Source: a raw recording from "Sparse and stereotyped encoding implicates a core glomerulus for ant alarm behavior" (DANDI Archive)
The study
The authors image odour-evoked calcium responses in the antennal lobe, the brain's first smell centre, of living clonal raider ants (Ooceraea biroi). They ask how alarm pheromones are represented across glomeruli and how alike this is between individuals. Alarm pheromones, general odorants and a paraffin oil control were tested.

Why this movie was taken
It is one trial of many, from the unilateral alarm pheromone set: 48% 4-methyl-3-heptanol, an ant alarm pheromone, given from 2.3 to 7.3 s to a worker 97-104 days into adulthood. GCaMP6s (ObirOrco-QF2, 15xQUAS-GCaMP6s) in olfactory sensory neuron axons brightens as calcium rises. Two-photon, right antennal lobe; up is lateral, right is anterior, though the picture may be rotated or mirrored. Left panel: fluorescence, dim planes brightened. Right panel: largest rise over the first two volumes among the planes, black 0% or less to white +150%; falls are not shown, and movement or depth drift can cause speckle, patches or bright edges. Both project 8 of 33 planes (35-140 µm deep, 15 µm apart), so depth is lost. Sideways movement was corrected; bleaching was not. 40 volumes, about 1.2 s apart, 0-47.18 s; 0.385 µm per pixel.

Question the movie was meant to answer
Does fluorescence in the antennal lobe change around the odour pulse, and if so where, when and for how long?

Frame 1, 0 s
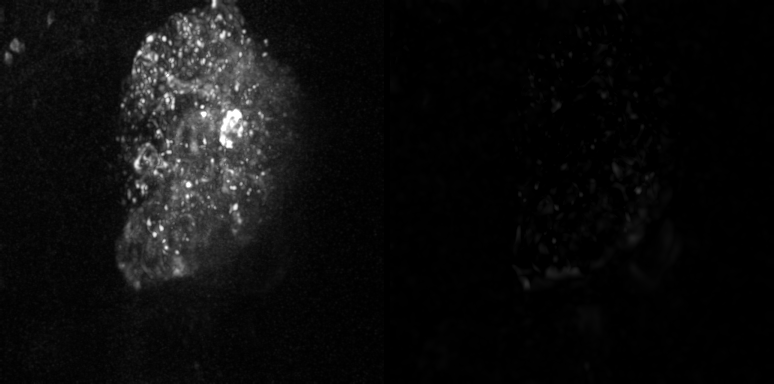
The antennal lobe is the first relay for smell in the ant brain. Each olfactory sensory neuron in the antenna usually expresses one odorant receptor together with the co-receptor Orco, and sends its axon to a glomerulus, where axons carrying the same receptor meet local interneurons and projection neurons. Clonal raider ants have roughly 500 glomeruli, so an odour's identity can be read as which of them become active. When 4-methyl-3-heptanol binds its receptors, the neurons should depolarise, fire, and let calcium into their terminals, where GCaMP6s brightens. This trial asks which glomeruli respond to this alarm pheromone and for how long.

About two seconds before the odour, the lobe is at rest. GCaMP6s fluorescence outlines the sensory axon neuropil, including some rounded, rimmed profiles that are probably glomeruli. A few much brighter patches and many puncta probably mark dense or strongly expressing terminals, or autofluorescent granules; steady brightness alone does not mean activity. The change panel shows only faint specks and a weak edge at one end of the lobe, as noise and slight movement would give. Because this volume helps set the baseline, near-zero change is partly built in and cannot rule out spontaneous firing.

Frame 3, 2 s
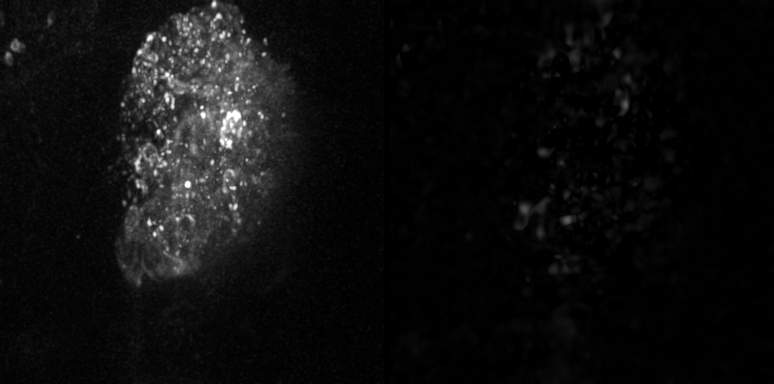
The sensory axons show no clear odour response yet, although the pheromone pulse has just begun. This volume was taken around valve opening, and odour still has to reach the antenna, bind receptors and drive spikes before calcium and then GCaMP6s can rise in the terminals.

Small, weak rises are scattered through much of the lobe, and none fills a whole glomerulus or matches a brightening in the fluorescence. Before the odour, a faint rounded patch rose near the end of the lobe that had the weak edge, then vanished within one volume. In that region, curved glomerulus-like rims came into view while some puncta faded, so the tissue probably shifted slightly in depth, perhaps from muscle or fluid movement in the living ant. Brief spontaneous firing cannot be excluded. The change panel also looks livelier partly because this is the first volume outside the baseline. The brightest terminal cluster dims slightly, which a small depth shift would also produce, so its brightness still says little about activity.

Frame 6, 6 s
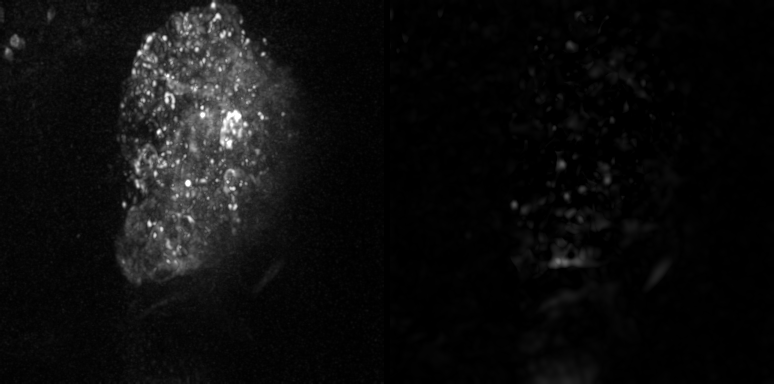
The sensory axons still show no clear glomerular calcium response almost four seconds into the pheromone pulse. GCaMP6s usually brightens within about a second of strong firing, so a large response in the sampled planes should be visible by now. Instead, the lobe shows small, weak rises: a curved patch beside the brightest terminal cluster persists to 5 s and then nearly disappears, while no rounded, glomerulus-sized territory rises and holds.

Movement probably explains much of the change. An elongated structure outside the lobe appears at 4 s, fades at 5 s and returns at 6 s, while the weak rises at 5 s partly resemble those at 2 s. Tissue may be shifting in and out of the sampled planes, perhaps with muscle contraction. The new band at 6 s follows the lobe's border, as displacement would produce. The pheromone could still be activating a few glomeruli weakly, or between the displayed planes; delayed odour arrival is also possible.

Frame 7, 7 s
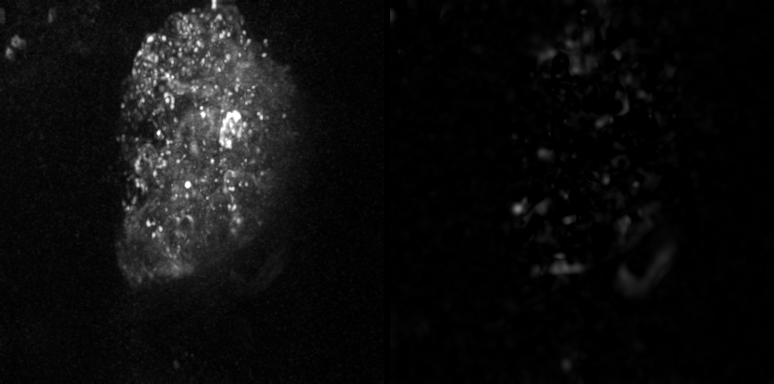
The sensory axons show no convincing glomerular response as the five-second pulse ends. Every territory that rises is small or is only an outline, and the brightest terminal cluster holds steady between 6 and 7 s. Slow odour arrival remains possible, because odour must travel from the valve through tubing to the antenna, and a late or offset response could still follow.

What changed most is probably the tissue's position. Beyond the lobe's end, the straight strand of 6 s gives way to a hooked band, while faint streaks nearby disappear. These structures lie outside the glomerular neuropil and could be trachea, muscle or sheath. Within the lobe, many puncta near that end fade and the neuropil looks smoother, as if another depth had entered the sampled planes. The rise along the border persists but weakens. A very faint open ring appears beside the brightest terminal cluster; it is no stronger than the baseline fluctuations, so a displaced glomerular rim and the first calcium in terminals cannot be told apart. A small spot at the lobe's margin strengthens from 6 s, but it is punctum-sized, so local calcium entry and movement cannot be separated either. The alarm odour may itself provoke muscle contraction, but similar shifts began before it.

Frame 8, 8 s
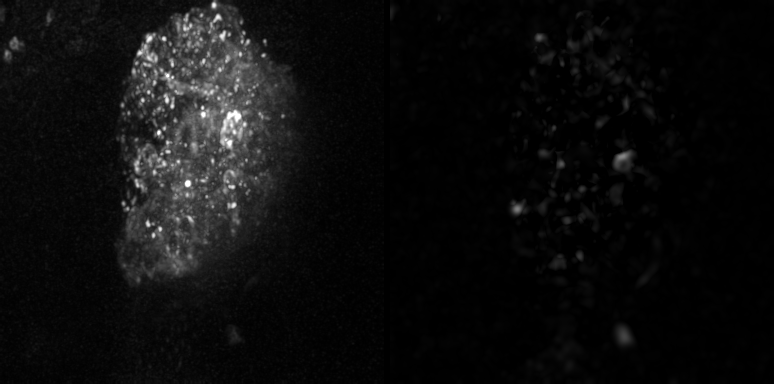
The sensory axons of one glomerulus-sized territory, beside the brightest terminal cluster, begin to load with calcium about a second after the valve closes. The faint open ring at this spot at 7 s has become a stronger, nearly filled, rounded patch with a brighter rim, so the ring may have been the start of the response. The fluorescence itself also brightens here, by roughly two thirds in the part of the patch nearest the cluster, where it had stayed flat since the start. Calcium entering axons that share one receptor could produce this shape. The timing would fit late odour arrival, slow accumulation of calcium signal or an offset response.

A second, smaller spot starts to rise in the same volume at the lobe's opposite end, away from the outside strand. It is still weak, but sharing an onset with the larger patch makes it worth following.

Movement remains an alternative. The hooked structure outside the lobe nearly vanishes, a compact body appears farther out in the fluorescence too, and the border band breaks up, so tissue is still shifting. The small marginal spot persists. A true response should hold here and decay smoothly, whatever the surrounding structures do.

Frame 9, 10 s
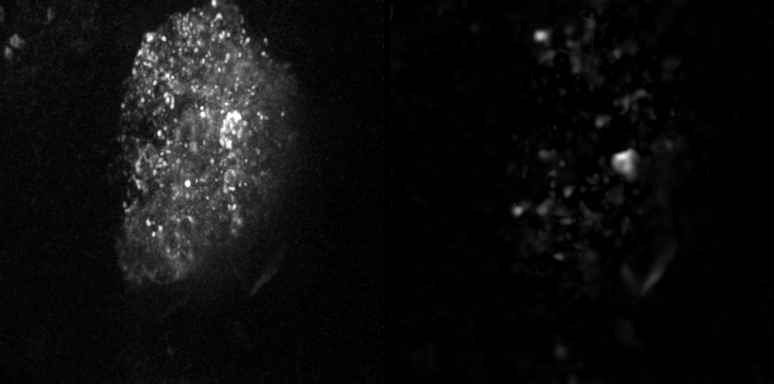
The sensory axons in the candidate glomerulus keep loading with calcium, although the valve closed more than two seconds ago. The patch beside the brightest terminal cluster stays in place, fills in further and strengthens for a second volume. Its fluorescence also rises, to more than twice the earlier level in the part nearest the cluster. Meanwhile, a straight strand reappears outside the lobe and nearby weak rises rearrange. That persistence favours activity in axons sharing a receptor over a passing shift, though slow depth drift could also produce a ramp.

The smaller spot at the lobe's opposite end rises sharply in the same volume and brightens in the fluorescence too. It is about half as wide as the candidate, so it may be a small glomerulus or the edge of a larger one caught in a sampled plane. Two separate sites loading together, while most of the lobe between them shows no coherent rise, fit a sparse odour response better than tissue movement does.

A rise this late suggests that pheromone reaches the antenna late or lingers there, or that firing outlasts the pulse; an offset response is less likely if the faint ring at 7 s was its start. A curved patch beside the brightest cluster also strengthens, but it rose and faded before, so it carries less weight.

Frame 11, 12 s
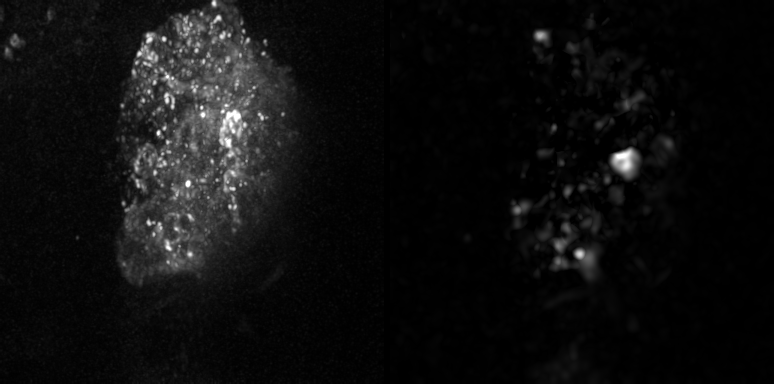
The axons in the candidate glomerulus hold their rise and gain more calcium, almost five seconds after the valve closed. The patch keeps its place at 11 s, then fills more evenly and strengthens by 12 s, and its fluorescence nearest the cluster is now about two and a half times the earlier level while tissue elsewhere shifts. This favours activity in axons sharing a receptor. Such a long rise exceeds the usual lag of GCaMP6s, so firing probably continues, perhaps because pheromone lingers around the antenna. Slow depth drift could still contribute, and no decay has begun to test this.

The smaller spot at the lobe's opposite end also holds its place and strength through 11 and 12 s, so both sites probably remain active. The curved patch beside the brightest cluster weakens after 11 s, so I give it little weight. Near the lobe's end, a bright punctum appears at 11 s and strengthens, joined by small irregular rises and a diffuse patch. Puncta there also brighten in the fluorescence as the outside strand fades and the lobe's edge changes, so returning tissue explains this better than newly recruited glomeruli.

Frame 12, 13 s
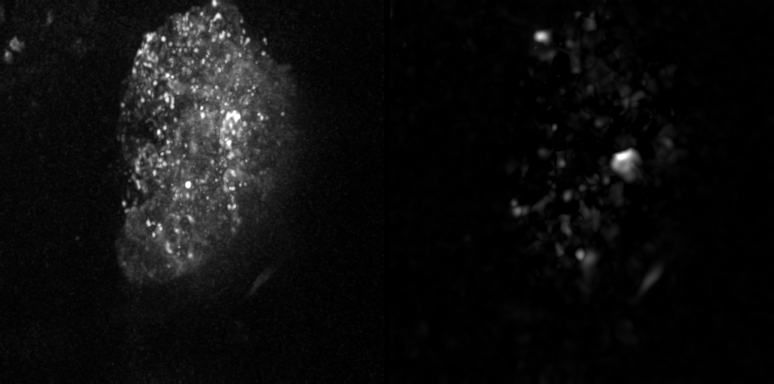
The axons in the candidate glomerulus keep their calcium high about six seconds after the valve closed. The patch keeps its place and size, but its centre and the side toward the lobe's end dim, while the opposite rim stays near the top of the display scale. Fluorescence at that rim has not fallen either. Axons sharing a receptor should clear calcium roughly together, so this lopsided dimming more likely comes from a small tilt or depth shift than from slowing activity.

Tissue did move in the same interval: the strand outside the lobe returns in both panels, while the bright punctum and irregular rises near that end weaken, supporting my view that they were displaced tissue. The smaller spot at the lobe's opposite end strengthens slightly instead of falling, so it does not follow this shift. The small marginal spot remains bright. No further glomerulus-sized territory is recruited, so the response stays sparse in the sampled planes.

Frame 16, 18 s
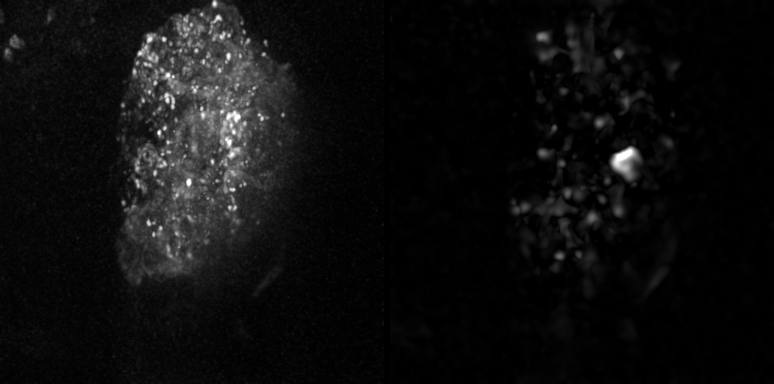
The axons in the candidate glomerulus reach their highest calcium about ten seconds after the valve closed. The patch fills almost completely at 16 and 17 s, when fluorescence in its core is roughly three times its starting level, then regains its notch at 18 s with the core only slightly dimmer and one rim at the top of the display scale. The diffuse patch and punctum near the lobe's end change in step with the notch, weak at 15 s, back at 16 and 17 s, nearly gone at 18 s, as if the brain alternates between two positions.

The smaller spot at the lobe's opposite end behaves differently: it holds to 17 s, then loses over a third of its rise by 18 s. Its axons may be starting to clear calcium, although the same tissue swing could exaggerate the drop. If so, the two sites have separate time courses, as different receptors or sampling depths could give.

A faint, ring-like, glomerulus-sized territory beside the candidate, present weakly since 10 s, follows the swings. Displaced tissue could explain it, but so could a weak response in a neighbouring glomerulus that moves in and out of a sampled plane. The small marginal spot dims.

The candidate's fixed place favours axons that keep firing, perhaps under lingering pheromone. Slow depth drift and activity unrelated to the pulse remain possible.

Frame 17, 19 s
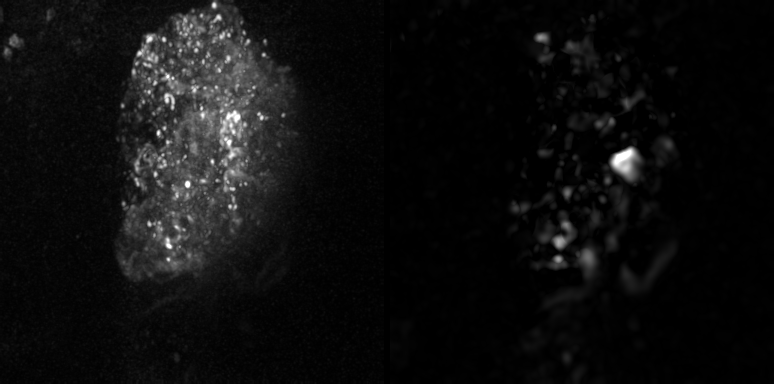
The axons in the candidate glomerulus keep a high calcium signal almost twelve seconds after the valve closed, with no further fall since 18 s. The patch stays in place and its notch fills again, while one rim remains at the top of the display scale, where any further rise would be hidden.

The brain has probably swung back to its other position. Near the lobe's end, the punctum, diffuse patch and a curved rise return together, puncta there brighten in the fluorescence too, and the strand outside becomes a hooked band. The faint territory beside the candidate also strengthens again in step; this shows that movement changes its visibility, but not whether its axons are weakly active. The small spot at the opposite end does not regain its earlier strength, which supports the view that its axons are clearing calcium.

This swing changes the candidate's notched side but hardly its bright core, so quick movement probably accounts for its changing shape and not for its rise. Sustained firing in axons sharing a receptor still fits, as does slow depth drift. Only a smooth fall spanning both positions would show the axons clearing calcium.

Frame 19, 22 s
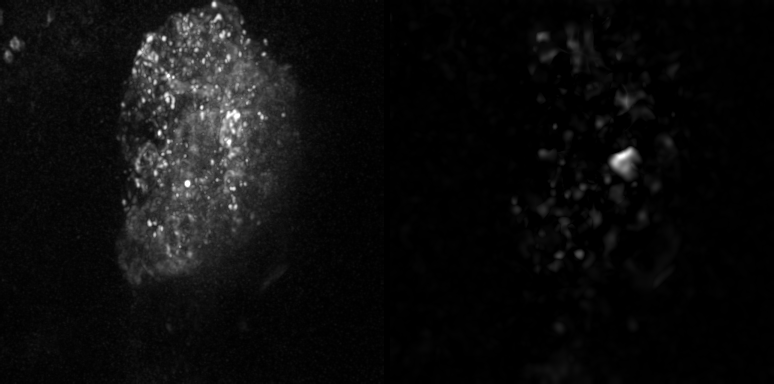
The axons in the candidate glomerulus keep a high calcium signal to 21 s, then dim by 22 s, more than fourteen seconds after the valve closed. The patch fills almost completely first; within one volume its notch returns and its bright core shrinks to a single rim, though it keeps its place and remains the strongest rise in the lobe.

The brain probably swings back to its other position in that same volume. Near the lobe's end, the punctum, diffuse patch and curved rise stay strong at 21 s and collapse together at 22 s, puncta there fade in the fluorescence too, and the faint neighbouring territory weakens. This explains the notch. The small spot at the lobe's opposite end also falls by half, to well under its strength in the same notched position at 18 s, so its axons have probably cleared much of their calcium.

The candidate's core also dims, unlike in the previous swing, and is dimmer than in the notched form at 18 s. Its axons may therefore be starting to clear calcium too, or movement affects the core more than I judged at 19 s. If clearance has begun, the patch should stay dimmer when the tissue swings back.

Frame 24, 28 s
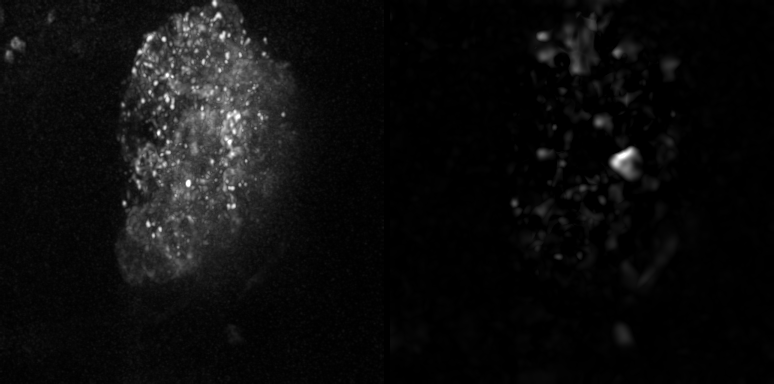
The axons in the candidate glomerulus still hold much of their calcium over twenty seconds after the valve closed, but they have probably begun to clear it slowly. The patch refills from 23 s and is nearly complete by 25 s, yet its filled form stays weaker than at 17 or 21 s, meeting the test I set at 22 s. Its notch returns by 28 s with the core about as bright as at 22 s but dimmer than at 18 s. Part of the sharp drop at 22 s was movement, because the faint neighbouring territory again grows and fades with the filling; the lower level that remains across both positions is better explained by falling calcium.

GCaMP6s usually dims within a few seconds once firing stops, so so gradual a fall would need continued calcium entry, from lingering pheromone or persistent firing. A lasting depth shift also contributes to what is seen: by 28 s the brightest terminal cluster and many puncta look dimmer, while diffuse patches strengthen at the lobe's opposite end. The small spot there recovers a little of its lost strength in these volumes, so movement still affects it.

A small rounded patch between the brightest cluster and the lobe's middle also strengthens by 28 s. Late recruitment is possible, but its timing with these wider changes makes displaced tissue more likely.

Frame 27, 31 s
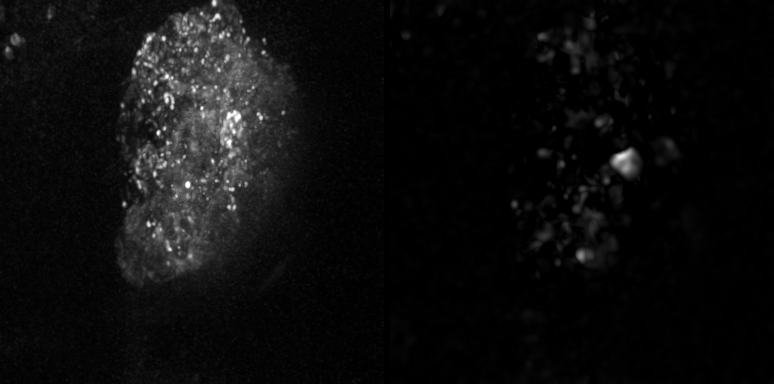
The axons in the candidate glomerulus go on clearing calcium slowly, about 24 seconds after the valve closed, though their signal is still the strongest in the lobe. The patch's brightest rim dims by 30 s and stays below its 28 s level at 31 s, even as the notch fills in. Both forms are now weaker than before, the notched one than at 28 s and the filled one than at 25 s, so movement between two positions does not account for the fall. Bleaching is too slow to explain it, because the rest of the lobe hardly dims over the same volumes.

The brain probably swings back to its other position. The strand outside the lobe sharpens at 29 s and then fades, while by 31 s the punctum and diffuse patches near the lobe's end return with the faint neighbouring territory.

The brightest terminal cluster regains only part of its brightness and stays well below its level at the start, so some lasting depth shift remains likely. The small rounded patch I considered for late recruitment weakens from 29 s, and the diffuse patches at the opposite end fade too, which better fits displaced tissue.

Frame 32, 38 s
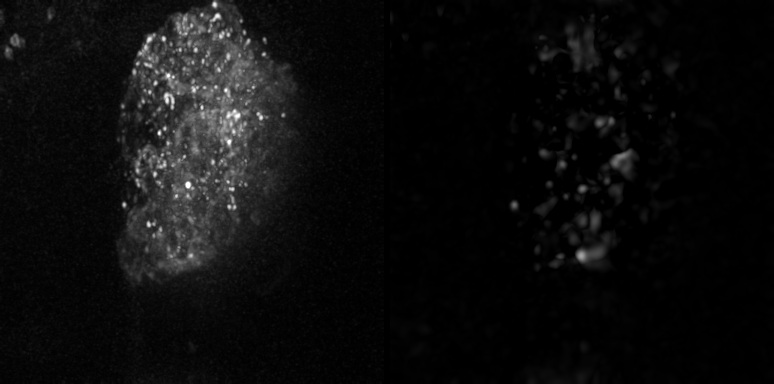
The axons in the candidate glomerulus continue to clear calcium, about 30 seconds after the valve closed. The patch stays strong to 33 s, softens at 34 s, and by 38 s is a dull grey remnant in the same place. It passes the test I set at 19 s fairly well: the filled form is dimmer at 36 s than at 31 s, and the notched form is much dimmer at 38 s than at 28 or 35 s. Fluorescence in its core has lost about half of its rise by roughly 35 s. GCaMP6s normally falls faster once firing stops, so this slow fall suggests that firing wanes gradually.

Movement still exaggerates the last step. The faint neighbouring territory has almost gone by 35 and 38 s, fading with the candidate as well as with the swings. The brightest terminal cluster dims in both volumes, and diffuse tissue appears beyond the lobe's end at 33 and 34 s before fading. The punctum near that end is strong at 38 s despite the notch, so my two-position picture was too simple. A sustained low signal in the next volumes would strengthen the case for clearance.

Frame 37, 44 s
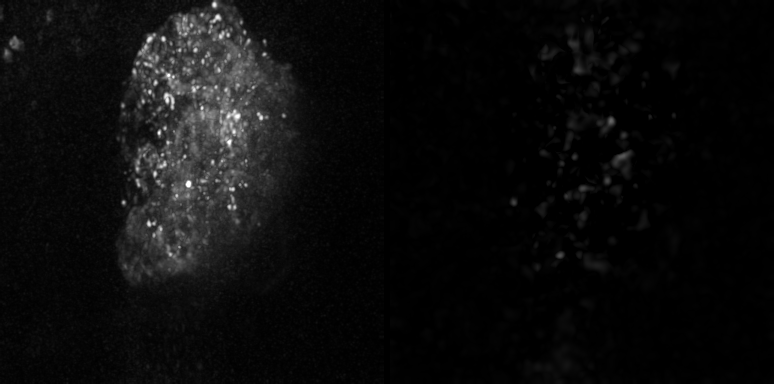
The axons in the candidate glomerulus go on clearing calcium, about 36 seconds after the valve closed. The patch stays low in the same place: it refills at 40 and 41 s only to a dull grey, then its notch returns and it ends dimmer at 44 s than at 38 s. Both forms now stay weak through another tissue swing, with the strand outside the lobe present at 39 and 40 s and the punctum near the lobe's end back at 41 s. Movement between those positions therefore cannot explain the decline.

So slow a fall far exceeds GCaMP6s's own decay, so firing would have to wane gradually, perhaps as lingering pheromone disperses. Bleaching explains little of it, because the lobe as a whole has lost only about a sixth of its fluorescence since the start while the candidate has lost most of its rise. Nor does the brain drift back to where it began: the brightest terminal cluster stays dim and the lobe's pattern of puncta remains unlike its first volumes. A slow drift out and back is therefore a poor explanation for this rise and fall, although one lobe region could still move differently from the rest. No new glomerulus is recruited.

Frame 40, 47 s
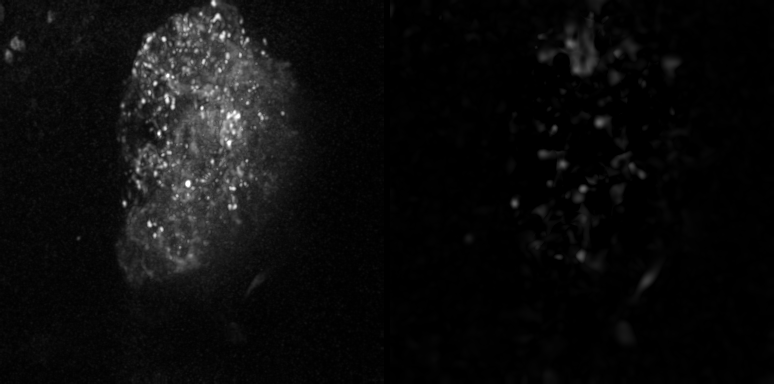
The axons in the candidate glomerulus end the recording near their starting calcium level, about 40 seconds after the valve closed. The patch regains a little strength at 45 s, then fades to a thin curved rim by 47 s, when two puncta appear beside it. That brief rebound coincides with the strand's return outside the lobe, so movement probably caused it.

Broad patches at the lobe's opposite end also strengthen at 45 s and stay, along with a small rounded patch near the brightest terminal cluster. A similar combination appeared at 28 s and then faded, so a recurring tissue position explains it better than late recruitment.

Overall, this trial shows one convincing response and one smaller probable one. The glomerulus beside the brightest cluster began to rise between 7 and 8 s, peaked near 17 s and then waned gradually, losing half its rise by about 35 s. The spot at the lobe's opposite end began with it but lost most of its signal by about 22 s. Lingering pheromone driving axons that share a receptor could sustain the first, with the second set by another receptor or by its depth. Repeats and a paraffin oil control are needed to tie either to the pheromone. A silent remainder of the lobe cannot be concluded, because depths between the displayed planes went unseen.

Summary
Olfactory sensory neurons carry odour signals to the antennal lobe, where axons sharing a receptor converge on one glomerulus, and GCaMP6s reports calcium entering their terminals. The lobe showed no coherent rise before the pulse or for most of it. One glomerulus-sized territory, about 11 µm across and beside the brightest terminal cluster, began to rise between 7 and 8 s, as the pulse ended. Its core was about three times its starting fluorescence by 17 s, then waned slowly, losing half its rise by about 35 s and nearly all by 47 s. A smaller spot at the lobe's opposite end rose at the same time but lost most of its signal by 22 s.

The tissue also shifted repeatedly, and the brightest cluster dimmed to the end without recovering, so some depth shift lasted. The lobe never returned to its starting pattern while the candidate did return to its starting level, and bleaching removed only about a sixth of the lobe's fluorescence. Neither therefore explains the rise and fall well, which favours calcium entering and leaving the axons.

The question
Yes, sparsely. Fluorescence rises in one glomerulus beside the brightest terminal cluster from about 8 s, peaks near 17 s and is nearly back by 47 s; it is clear in both panels. A smaller site at the opposite end rises from 8 s and mostly fades by 22 s. A faint territory next to the main glomerulus follows its time course weakly and may be a third site or displaced tissue. Most other rises follow movement.

A second trial of this pheromone in the same ant, although it moved more, shows rises at both main sites from the same volume, and a third ant trial with it shows a few compact rises starting at 7 to 8 s. Undiluted isopropanol in this ant gives no matching compact rise at 8 to 13 s, though its imaging depth matches poorly. The repeat makes a pheromone response likely, but no paraffin oil trial was available. Sparse activation agrees with other work, in which only a small fraction of about 500 glomeruli respond to alarm pheromones (PMC11265976). Depths between the displayed planes could hide more.

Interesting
1. The main response starts about 5 to 6 s after valve opening and outlasts the pulse by some 30 s. Similar onset in repeats suggests a shared delivery delay, and lingering pheromone or persistent firing could sustain it. I am fairly sure the calcium rise is real, but unsure what prolongs it. A photoionisation detector at the antenna, paraffin oil and lower concentrations would test this.

2. The two sites start together but fade at different rates. They may carry different receptors, or the smaller one may be the edge of a glomerulus that moved out of a sampled plane. Confidence is moderate that both are active and low about the difference. Finer depth sampling and glomerular registration would separate these.

3. The lobe and the structures outside it move repeatedly, beginning before the odour. Muscle contraction or haemolymph pumping could drive this, and alarm might alter it. The movement is fairly certain; its source and any link to odour are not. Simultaneous video of the body, a calcium-independent marker and odour-free trials would test it.

